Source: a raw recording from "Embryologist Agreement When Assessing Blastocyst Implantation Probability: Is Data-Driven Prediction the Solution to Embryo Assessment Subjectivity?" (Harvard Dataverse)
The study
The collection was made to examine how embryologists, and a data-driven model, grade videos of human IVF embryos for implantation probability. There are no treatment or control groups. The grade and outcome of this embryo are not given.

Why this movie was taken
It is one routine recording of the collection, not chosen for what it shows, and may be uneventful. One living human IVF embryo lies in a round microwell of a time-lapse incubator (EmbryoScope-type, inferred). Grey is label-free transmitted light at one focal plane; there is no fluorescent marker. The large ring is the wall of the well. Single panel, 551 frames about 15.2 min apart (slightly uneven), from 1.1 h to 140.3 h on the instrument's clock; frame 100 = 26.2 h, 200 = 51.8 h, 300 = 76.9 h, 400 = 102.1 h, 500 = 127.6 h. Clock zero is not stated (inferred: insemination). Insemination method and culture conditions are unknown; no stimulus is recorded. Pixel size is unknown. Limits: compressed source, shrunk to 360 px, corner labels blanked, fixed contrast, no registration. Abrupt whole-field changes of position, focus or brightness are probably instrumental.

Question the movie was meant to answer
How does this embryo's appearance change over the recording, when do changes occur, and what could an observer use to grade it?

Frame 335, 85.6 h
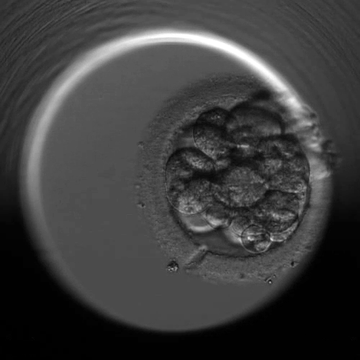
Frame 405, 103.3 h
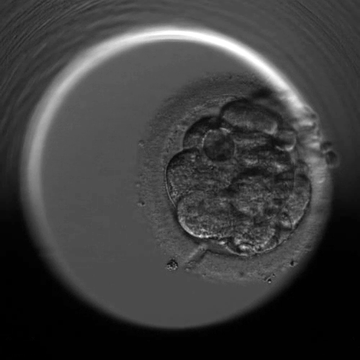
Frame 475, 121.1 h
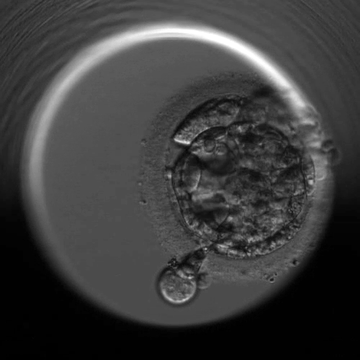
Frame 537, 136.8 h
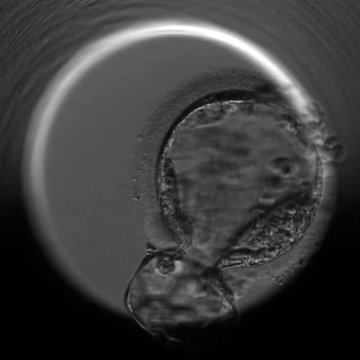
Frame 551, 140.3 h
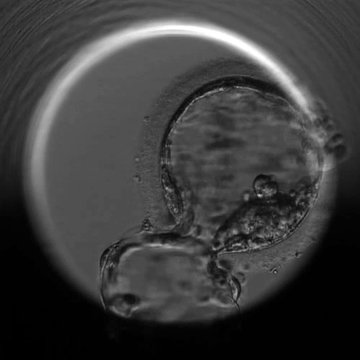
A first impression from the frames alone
A stalled compaction resolves in about an hour as the vacuolated cell disappears, and the first cavity later opens nearby. Seen: at 103.3 h a large round vacuole-like profile sits inside a cell bulging from the mass. At 104.4 h neither the profile nor the bulge is visible, the mass has a smoother common edge, and a gap lies between it and the zona on that side. A pale pocket then opens in the upper part of the mass by about 109 to 112.5 h. The notes describe the vacuole and the later cavity but do not connect them or say when the vacuole is lost. Inference: the cell may have burst, been drawn in by cortical tension, or discharged its fluid into an intercellular space that helped seed the cavity. Fluid-filled vesicles have been proposed as one source of early blastocoel fluid in mammalian embryos. The alternative is that the cell simply rotated out of focus, and the 4 to 8 h gap before a clear cavity weakens a direct link.

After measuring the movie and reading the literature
Vacuolated cell sinks in before the cavity opens
In one human IVF embryo a bulging cell with a large fluid-bubble-like profile sank toward the cell ball over about an hour and the bubble faded from view; the first cavity opened nearby more than three hours later, and no link between the two is shown.

What cannot be decided comes first: there is one focal plane, no dye and one event in one embryo. Whether the vacuole emptied, and whether its fluid reached the cavity, was not observed.

At 98-103 h the embryo is a fragmented, incompletely compacted morula. A cell bulging on the upper open side, earlier full of small vesicles, develops one round vacuole-like profile that grows to about 17.5 px in radius by frame 403, roughly 27 um across if the zygote is used as a ruler. Between frames 404 and 410 (103.0-104.6 h) the profile moves inward, darkens and fades, and the bulge edge retreats from about 75 to 48 px from the mass centre, leaving a gap under the zona. The stage is still and brightness steady. The event is therefore there, but it takes five or six frames and keeps a smooth outline, so a burst is unlikely. It is not the release of a stalled compaction either: neighbouring outlines had been fading for some hours and some cells stay outside.

My first reading allowed real shrinkage, because the fitted radius fell to 14 px. A stricter check weakens this. Against 64 matched texture sites the rim is clear to frame 405, marginal at 406-407 and absent from 408, and it widens from 1.5-2.0 to 3.0 px as it fades. Burial or defocus would look like that. Most of the rest of the mass hardly moves in plane, so the whole embryo did not turn in plane, but a roll of this cell in depth cannot be tested.

The cavity starts earlier than the first reader thought, as a bright seam at frames 421-423 (107.4-107.9 h), 3.3-3.8 h after the vacuole was last seen. The seam opens under a thin cap that had spread over the gap, about 22 px from the vacuole's last position and outside the mass edge. The sites are neighbours, not the same place.

None of three other movies repeats the sequence. One cavitates without a large vacuole, one still shows a large vacuole-like body as its cavity enlarges, and one withdraws a non-vacuolated protruding cell before a cavity opens near that pole. Compaction followed by cavitation is the ordinary order, so succession is weak evidence of cause.

I favour a cell drawn in by late compaction, with its vacuole hidden, followed by independent cavitation. Tension is inferred. Vacuolated cells that join compaction are a described class (PMC9627164). Vesicle release at lumen onset is known in mouse (PMC6912163), but without this silent delay. What remains is one timed example. The source paper could not be read.

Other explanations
1. The vacuole really shrank or emptied, unrelated to the cavity: 16%. For: radius 17.5 to 14.0 px. Against: the rim broadens and weakens in the same two frames and is within the wide-search null, so apparent size is unreliable.
2. It discharged between cells and helped seed the blastocoel: 5%. For: same quadrant, right order, a mouse precedent. Against: 3.3-3.8 h without a visible pocket; seam about 22 px away and outside the old mass edge; TYPJ cavitates without a large vacuole; FLJW still shows one as its cavity grows. None of these excludes it.
3. The single cell rolled or slid out of focus, intact, without being incorporated: 16%. For: one focal plane; broadening rim; a round body near (222-235,155) at frames 432-435 could be this cell, identity unknown. Against: the bulge outline itself retreats and a gap opens. Whole-mass in-plane rotation is not seen; out-of-plane roll cannot be tested.
4. Burst or lysis: 1%. Against: smooth outline to frame 408, no debris; 15 min sampling could miss a brief leak.

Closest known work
Nearest: PMC9627164 (opened, passages): time-lapse of human embryos with vacuoles on days 3-4; separates vacuole-containing cells that join compaction from those that do not. Same: a vacuolated cell and compaction. Left as new: only the frame-by-frame course in one embryo and the position and delay of the first seam; not found in the passages read.
PMC6912163 (opened, passages): mouse; vesicles released between cells in about 60 s as lumens start, and apicosome-like structures released over 2-3 h after lumen contact. Differs in species, labels and timing.
PMC9883889 (opened, passages): full and partial compaction with excluded or extruded cells in human embryos; no vacuole result in the passages returned.
PMC7571684 (opened, passages): refractile bodies used as cell markers in human embryos; those form in oocytes and keep their size, whereas this profile grew late.
PMC10656516 (not opened, abstract): fluid pressure opening microlumens at contacts.

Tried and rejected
Wide automatic circle fits were unstable (13 to 20 px in frames 397-401); narrow fits use a centre seeded by eye, so they are not blind. A matched 64-site null replaced the coarser 36-site null and weakened the claim at frames 406-407. A percentage about detections in my first draft had no measurement behind it and is withdrawn. Pocket thresholding failed at frames 437-438 and gives false patches before 421. A first motion script failed; template matching replaced it and recovered a known shift exactly, but it is unreliable where appearance changes (scores 0.39-0.55 at the vacuole; one edge-of-search match at the left lobe, frame 407).
Artefacts: stage drift, brightness change and repeated frames do not explain the event. No averaging was applied to the movie. The single plane is a projection-like view with no depth, so fading and apparent shrinkage could come from it; compression and downsizing could blur a thin rim. The retreat of the outline and the gap are much larger than drift. Searches for closer reports found none.

